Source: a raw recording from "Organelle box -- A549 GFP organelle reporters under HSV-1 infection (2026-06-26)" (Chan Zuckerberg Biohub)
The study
Live A549 human lung adenocarcinoma cells, each well carrying one GFP-tagged organelle marker, are left uninfected or infected with mCherry-tagged herpes simplex virus 1 (HSV-1) at MOI 3 and filmed by spinning-disk confocal every 3 hours.

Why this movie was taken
It is one of 32 infected fields (wells B1, C1) with this marker; 9 uninfected fields (well A1) are the control. The collection records organelle reporters during infection, and this field was not chosen for what it shows. Top left: GFP-tagged NPM1, a nucleolus marker, maximum projection that may not span the cells' whole depth. Top right: label-free phase, one plane. Bottom left: virus mCherry, which fills infected cells, one plane. Bottom right: Hoechst (DNA), one plane. There are 7 frames, at 0, 3, 6, 9, 12, 15 and 18 h after virus was added; 0.352 µm per pixel. Cells can move, divide or detach unseen between frames. Fluorescence uses gamma 0.7 and fixed contrast; the brightest parts can saturate. Bleaching, drift and focus are uncorrected. Fields of one well may overlap and are not independent replicates.

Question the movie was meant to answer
Do NPM1 distribution, DNA staining, cell shape and viral mCherry signal change over 18 h after virus is added, and if so when and in which cells?

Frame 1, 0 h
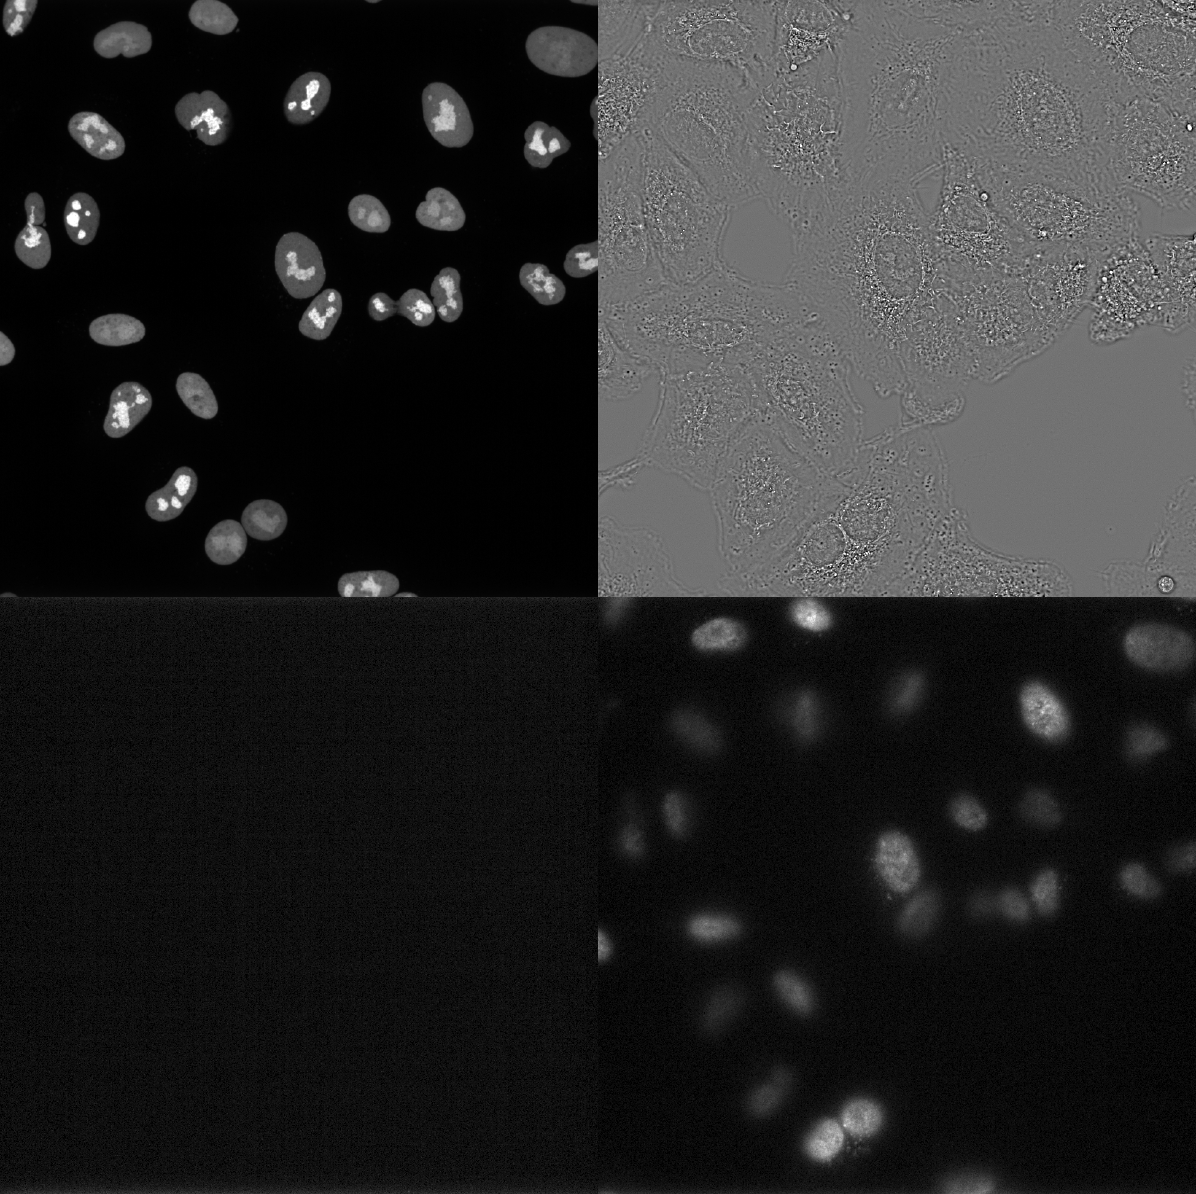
NPM1 is an abundant nucleolar protein that helps assemble ribosomes. Its pentamers condense with rRNA and basic proteins into the nucleolus's outer granular component, but it exchanges continually with the nucleoplasm, so its distribution reports nucleolar state. HSV-1 delivers its genome through nuclear pores, takes over host RNA polymerase II, and builds replication compartments inside the nucleus. In other work these compartments push chromatin aside and nucleolar proteins redistribute. The experiment asks whether and when that happens here, with mCherry marking cells that express viral genes.

At 0 h no cell shows mCherry above background, as expected before viral expression; this cannot tell us which cells virus has already reached. The A549 cells are spread flat, with granular cytoplasm and open gaps in the layer. Most nuclei hold NPM1 in one to several irregular, often lobed nucleoli, but a minority, including two adjoining nuclei low in the field, keep it mostly nucleoplasmic with only faint nucleoli. That variation therefore precedes detectable infection. Several of these nuclei also stain strongly with Hoechst, so cell-cycle stage, reporter level or dye-induced nucleolar stress may contribute. The single Hoechst plane blurs other nuclei, so dimness need not mean less DNA. Some nuclei are bilobed or constricted, a baseline irregularity that should not later be attributed to virus.

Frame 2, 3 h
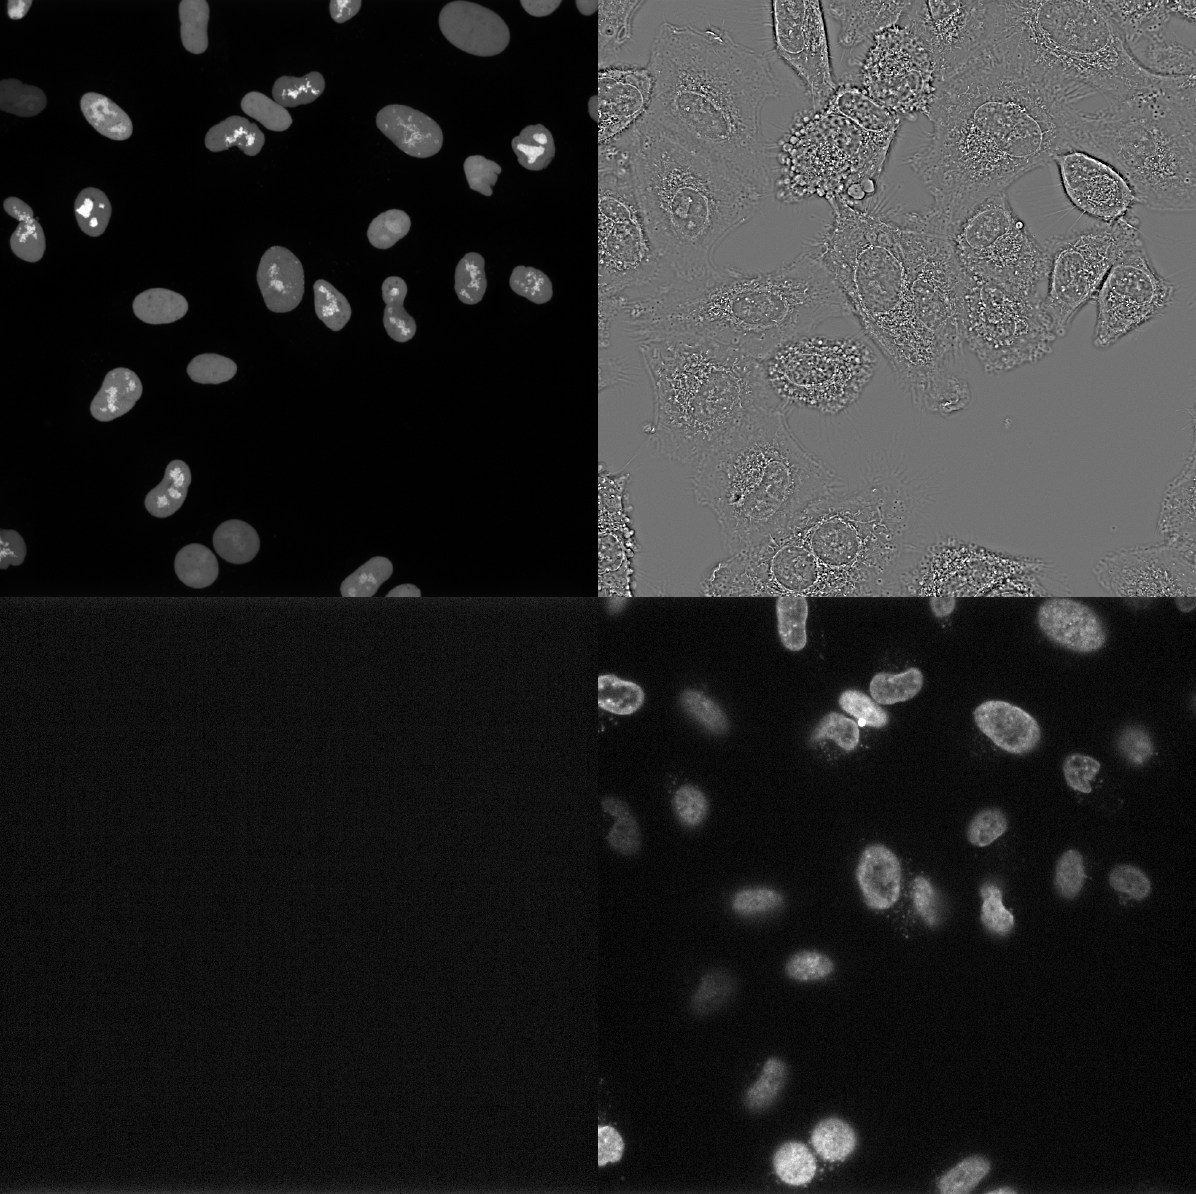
NPM1 is leaving the nucleoli, which are breaking up in many cells before any detectable mCherry. In the large central nucleus and its neighbours, broad lobed nucleoli have become thin, beaded clusters, while the two adjoining nuclei low in the field and the oval nuclei left of centre lose even the faint nucleoli they had. The median nuclear ratio of brightest to background NPM1 falls from about 3.3 to 2.2. The response is uneven: one nucleus at the left and one at the upper right keep compact, bright nucleoli.

Two uninfected fields filmed and stained alike keep compact nucleoli, so Hoechst, light or bleaching alone is an unlikely cause and an early effect of virus exposure is likely. In other work, inhibiting the polymerase II kinase CDK9 disperses nucleolar granular proteins, whereas blocking polymerase II catalysis barely does (PMC10723795), and the viral protein UL24 alone can redistribute NPM1 (PMC3019417). Neither route is reported here.

Several cells have contracted into thicker, granular bodies while others stay flat; uninfected cells stay mostly flat. Sharper Hoechst may partly reflect nuclei entering the focal plane, but the contracted cell at the upper left edge already has a chromatin rim.

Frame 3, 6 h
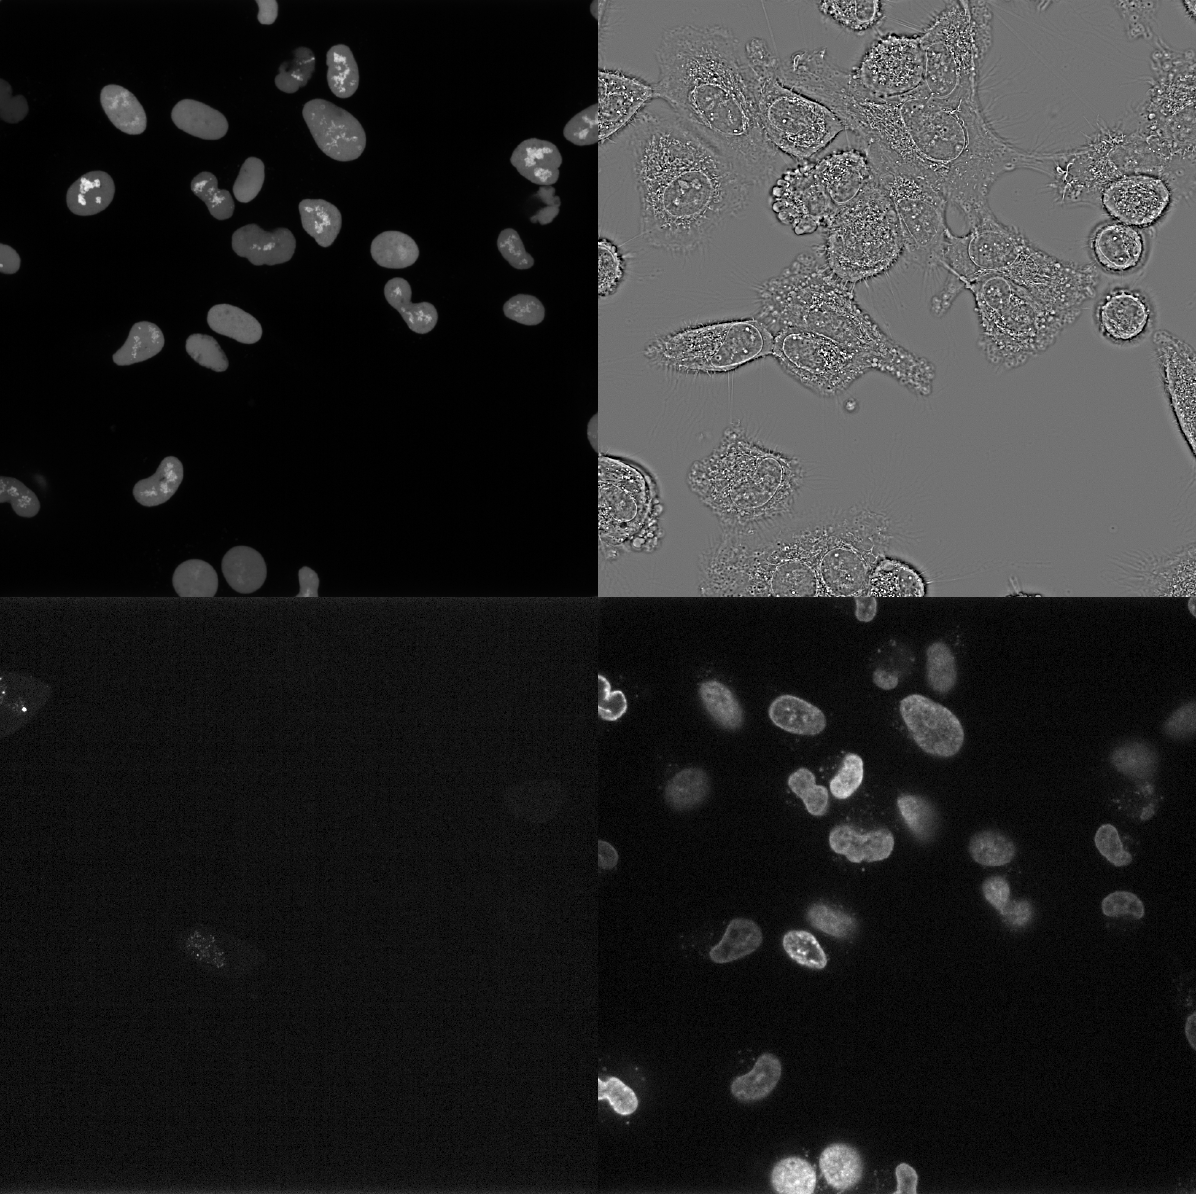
Viral gene expression has become detectable, but in only a few cells: mCherry shows in the cell at the upper left edge, in the small oval nucleus left of centre, and barely in a rounded cell at the right. In the oval nucleus it is granular and overlies Hoechst, so a viral product is probably gathering at nuclear replication or assembly sites.

Both clearer positive nuclei have largely nucleoplasmic NPM1, with chromatin condensed into a rim and clumps, as expected when replication compartments displace it. Their likely precursors at 3 h were contracted cells with dispersed NPM1. The oval one probably had only faint nucleoli at 0 h, so that cell cannot show when virus began to act, but nucleolar breakup across the field did precede mCherry.

The two adjoining lower nuclei stay dispersed without mCherry, and one nucleus at the left keeps compact nucleoli. Because uninfected nuclei keep their nucleoli, dispersal without mCherry may mean infection below detection or a response to exposure, but it does not identify infection in a single cell. Two other cells at the right have also rounded without clear mCherry; their nuclei look interphase, making mitosis unlikely and early infection plausible.

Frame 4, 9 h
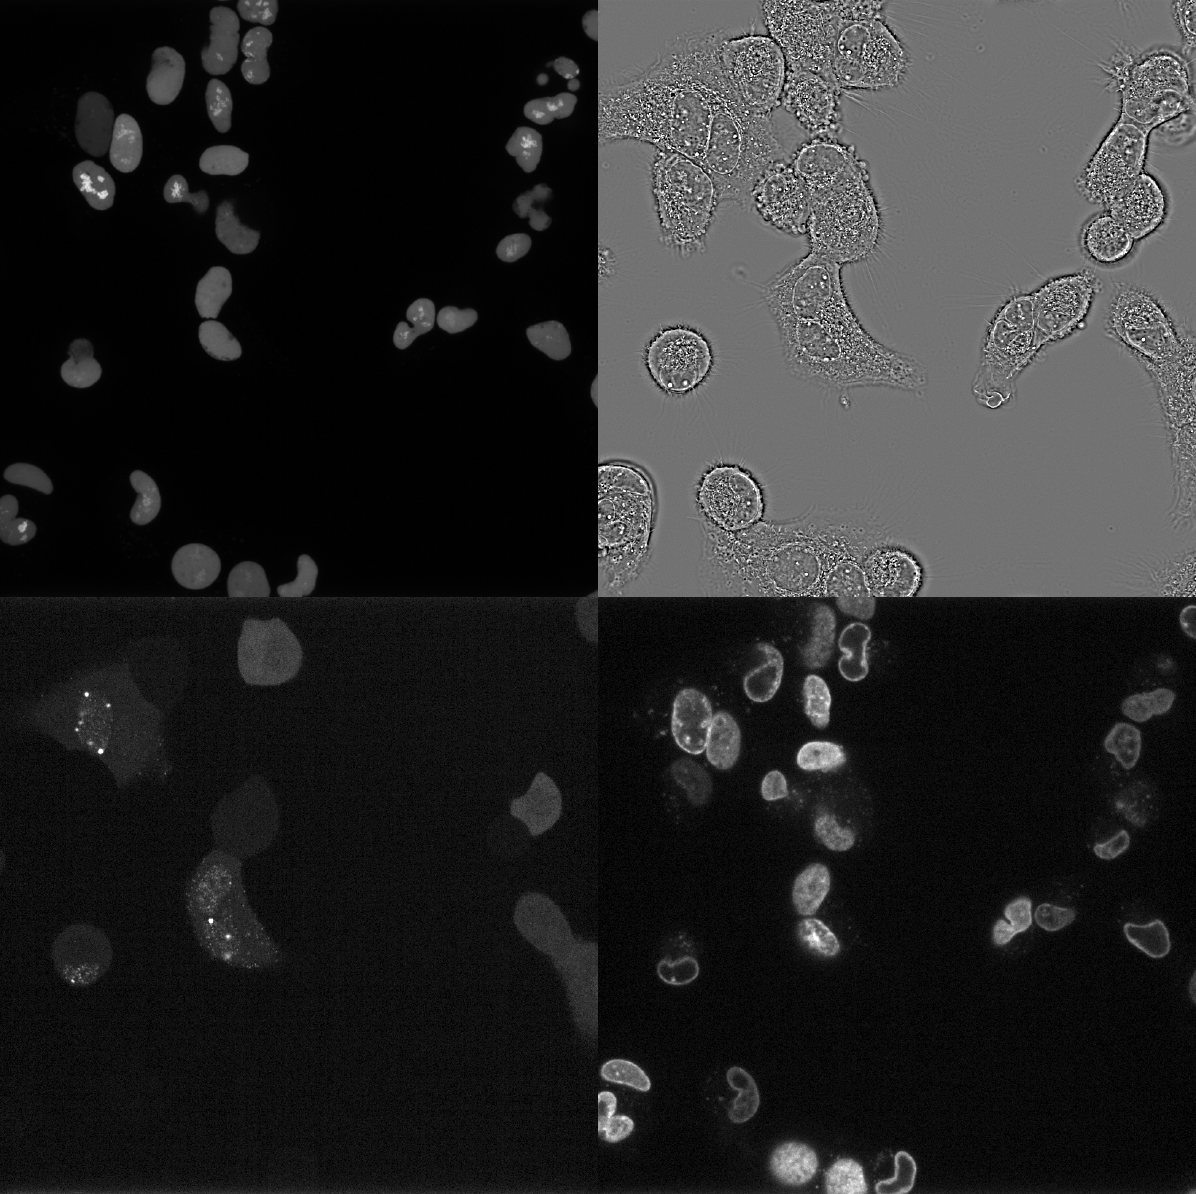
Viral gene expression has spread, with mCherry now above background in about ten cells, several only faintly. Some show it only diffusely, others also as grains over nuclei. Two neighbours at the upper left have probably fused: at 6 h only the edge cell was positive, and now even mCherry fills one body around both its rimmed, NPM1-poor nucleus and the flat neighbour's NPM1-rich, rimless one. The nuclei still differ nearly fourfold in NPM1, so NPM1 has not mixed between them. Overlap cannot be excluded in one plane.

Grains sit only over the rimmed nucleus there, the brightest ringing it. Near the centre some lie outside both nuclei of another shared or touching body, so replication sites alone cannot explain them; particle assembly or aggregated protein is possible.

Chromatin margination has become widespread: several nuclei are hollow with a thin Hoechst rim, as expected if replication compartments fill the interior. Rims without clear mCherry low in the field suggest remodelling can precede detectable reporter.

The mCherry-negative left nucleus keeps compact nucleoli; the two lower nuclei stay dispersed, rimless and negative. Flat cells have retracted, cutting the covered area from about 79% at 0 h to 46%, while uninfected fields fill in; adhesion loss is probable.

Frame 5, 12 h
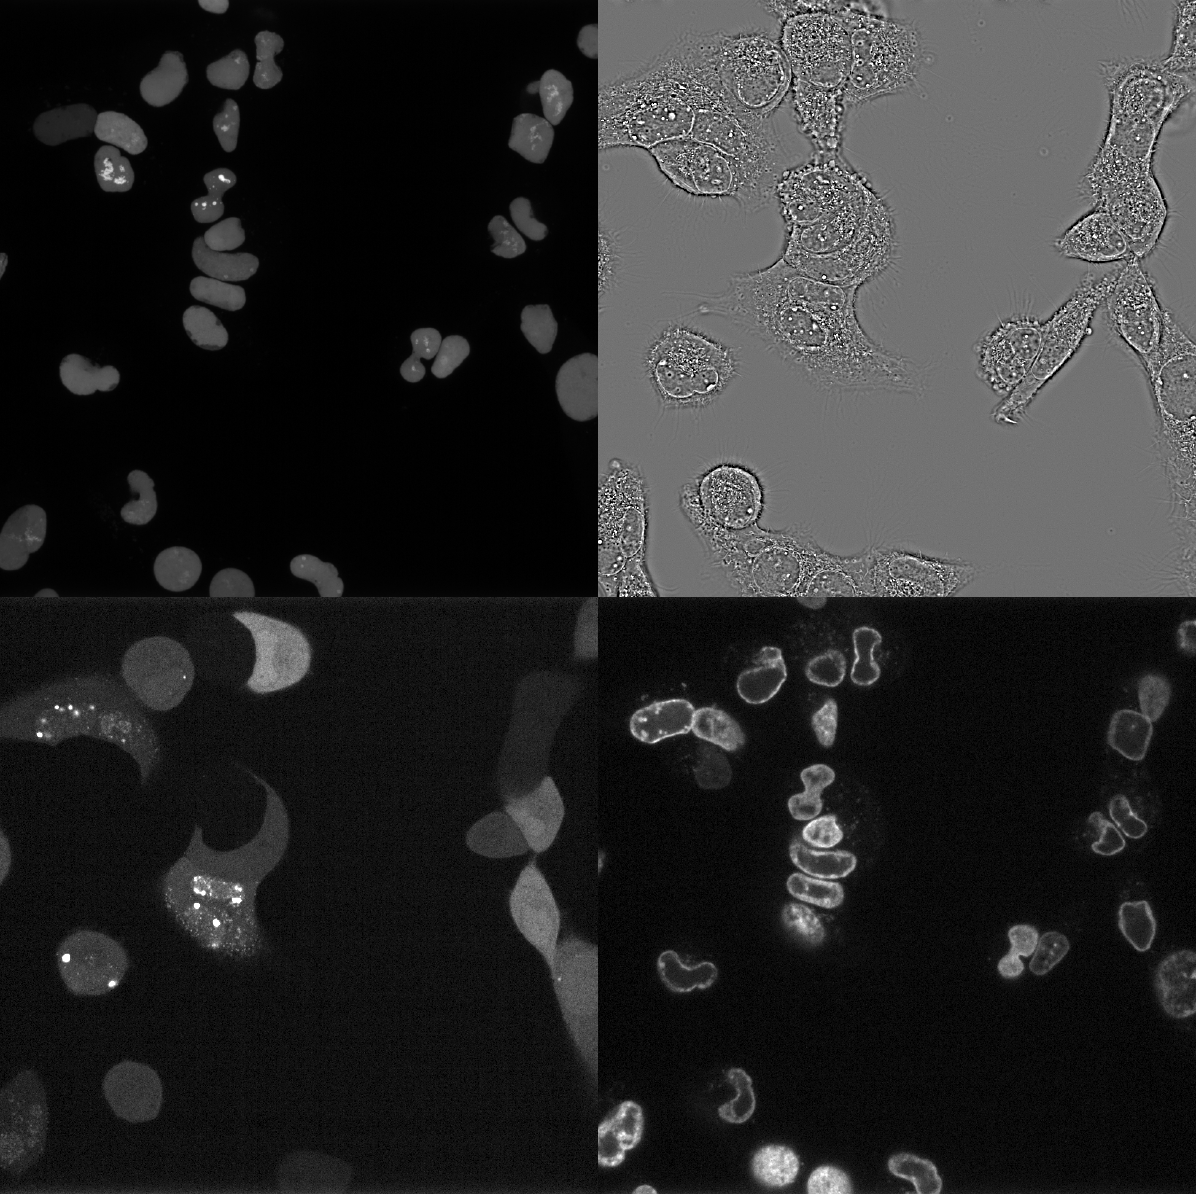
Infection has advanced across the field: viral expression is now clear in more than a dozen cells, including the rounded cell low in the field whose chromatin rim preceded mCherry. Chromatin margination has deepened alongside it. The upper-left edge cell's nucleus is hollow with a rim and clumps, and two nuclei in the central column have developed rims, probably as replication compartments expand. In the joined upper-left body, grains now also lie over the second nucleus, so viral product has reached it after the cytoplasm became shared.

In the round cell at the left, fine grains have given way to two large foci at opposite ends of its hollow nucleus, suggesting viral protein accumulates or coalesces there. The bright upper cell remains diffuse, so grains do not simply follow expression level.

Two nuclei without clear mCherry, the one at the left and a bilobed one in the central cluster, keep compact NPM1 foci while infected neighbours curve around them. This links nucleolar loss to infection, although the two lower nuclei remain dispersed, mCherry-negative and rimless. Several rounded cells have respread and the covered area has stopped shrinking, so retraction is not one-way in every cell.

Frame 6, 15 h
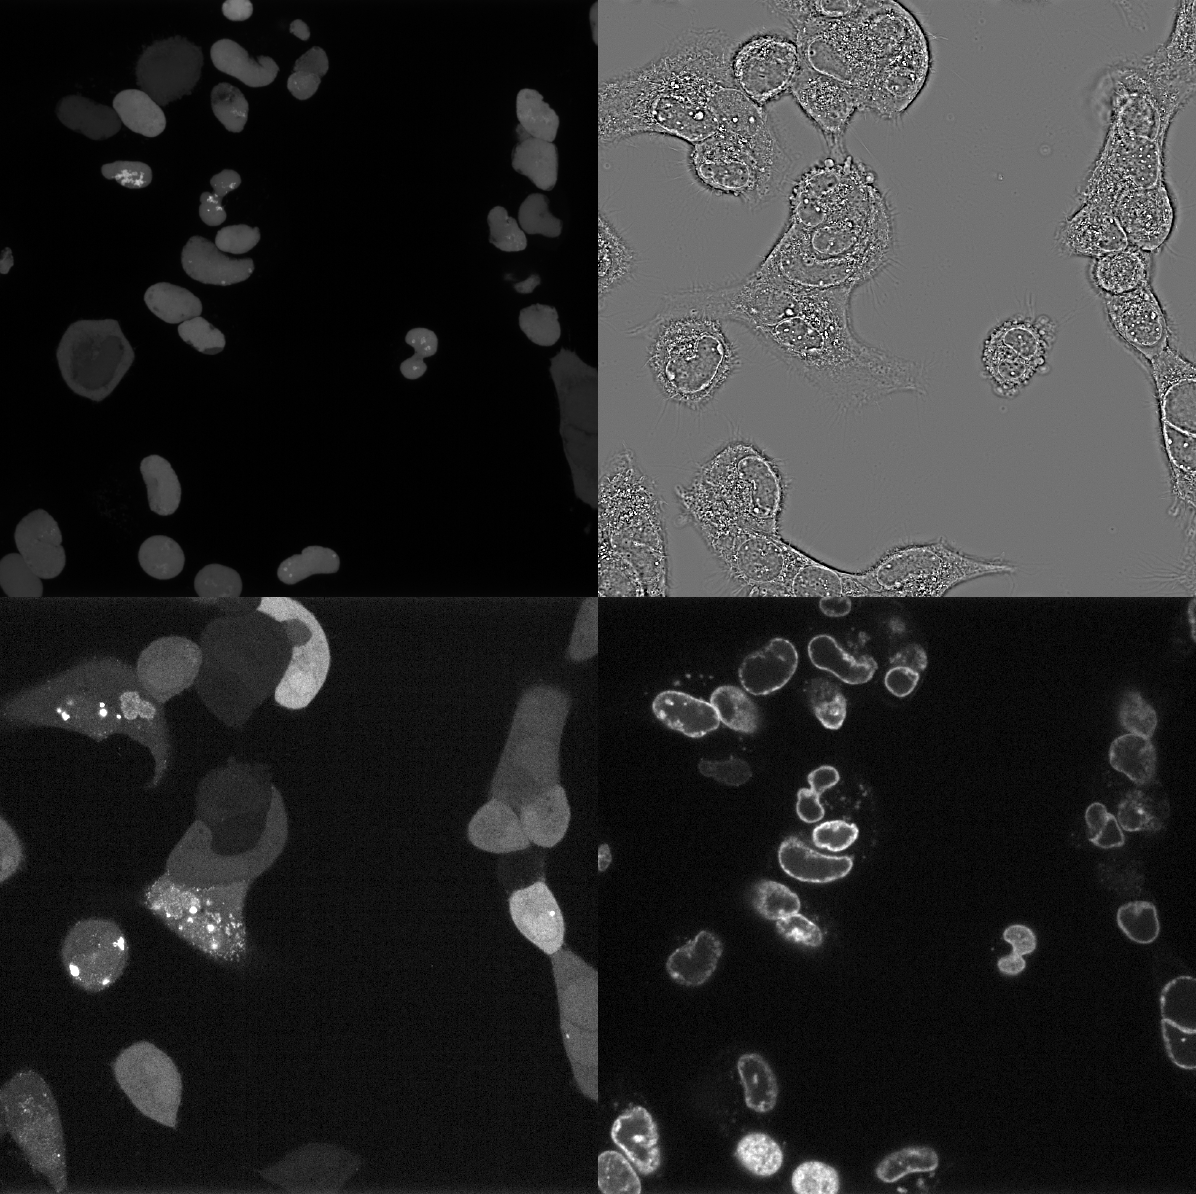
Some infected cells have lost nuclear confinement of NPM1. In the round cell at the left, NPM1 was almost wholly nuclear at 12 h but is now about 1.7 times brighter in cytoplasm than nucleus; in the large cell at the right edge the two are about equal, and the round cell in the upper left is similarly dim and even. Hoechst rims persist and mCherry stays inside the cells, so mitosis, which releases NPM1 in uninfected fields, or gross plasma-membrane rupture is unlikely. The nuclear envelope or its pores have probably become leaky; in other work, HSV-1 impairs pores and then the envelope (PMC6584977). A leak alone should only equalise NPM1, so the darker nucleus suggests exclusion by replication compartments, cytoplasmic binding or altered transport.

In the upper-left body, mCherry over the second, later-involved nucleus has consolidated into a lobed cluster, probably merged replication compartments. In the granular central cell, grains line the border with its neighbour, as particles at the cell surface might.

The bilobed central nucleus now has a chromatin rim and weak mCherry around it, yet retains NPM1 foci, so dispersal need not precede detectable reporter. The compact nucleus at the left and the two dispersed lower nuclei remain mCherry-negative.

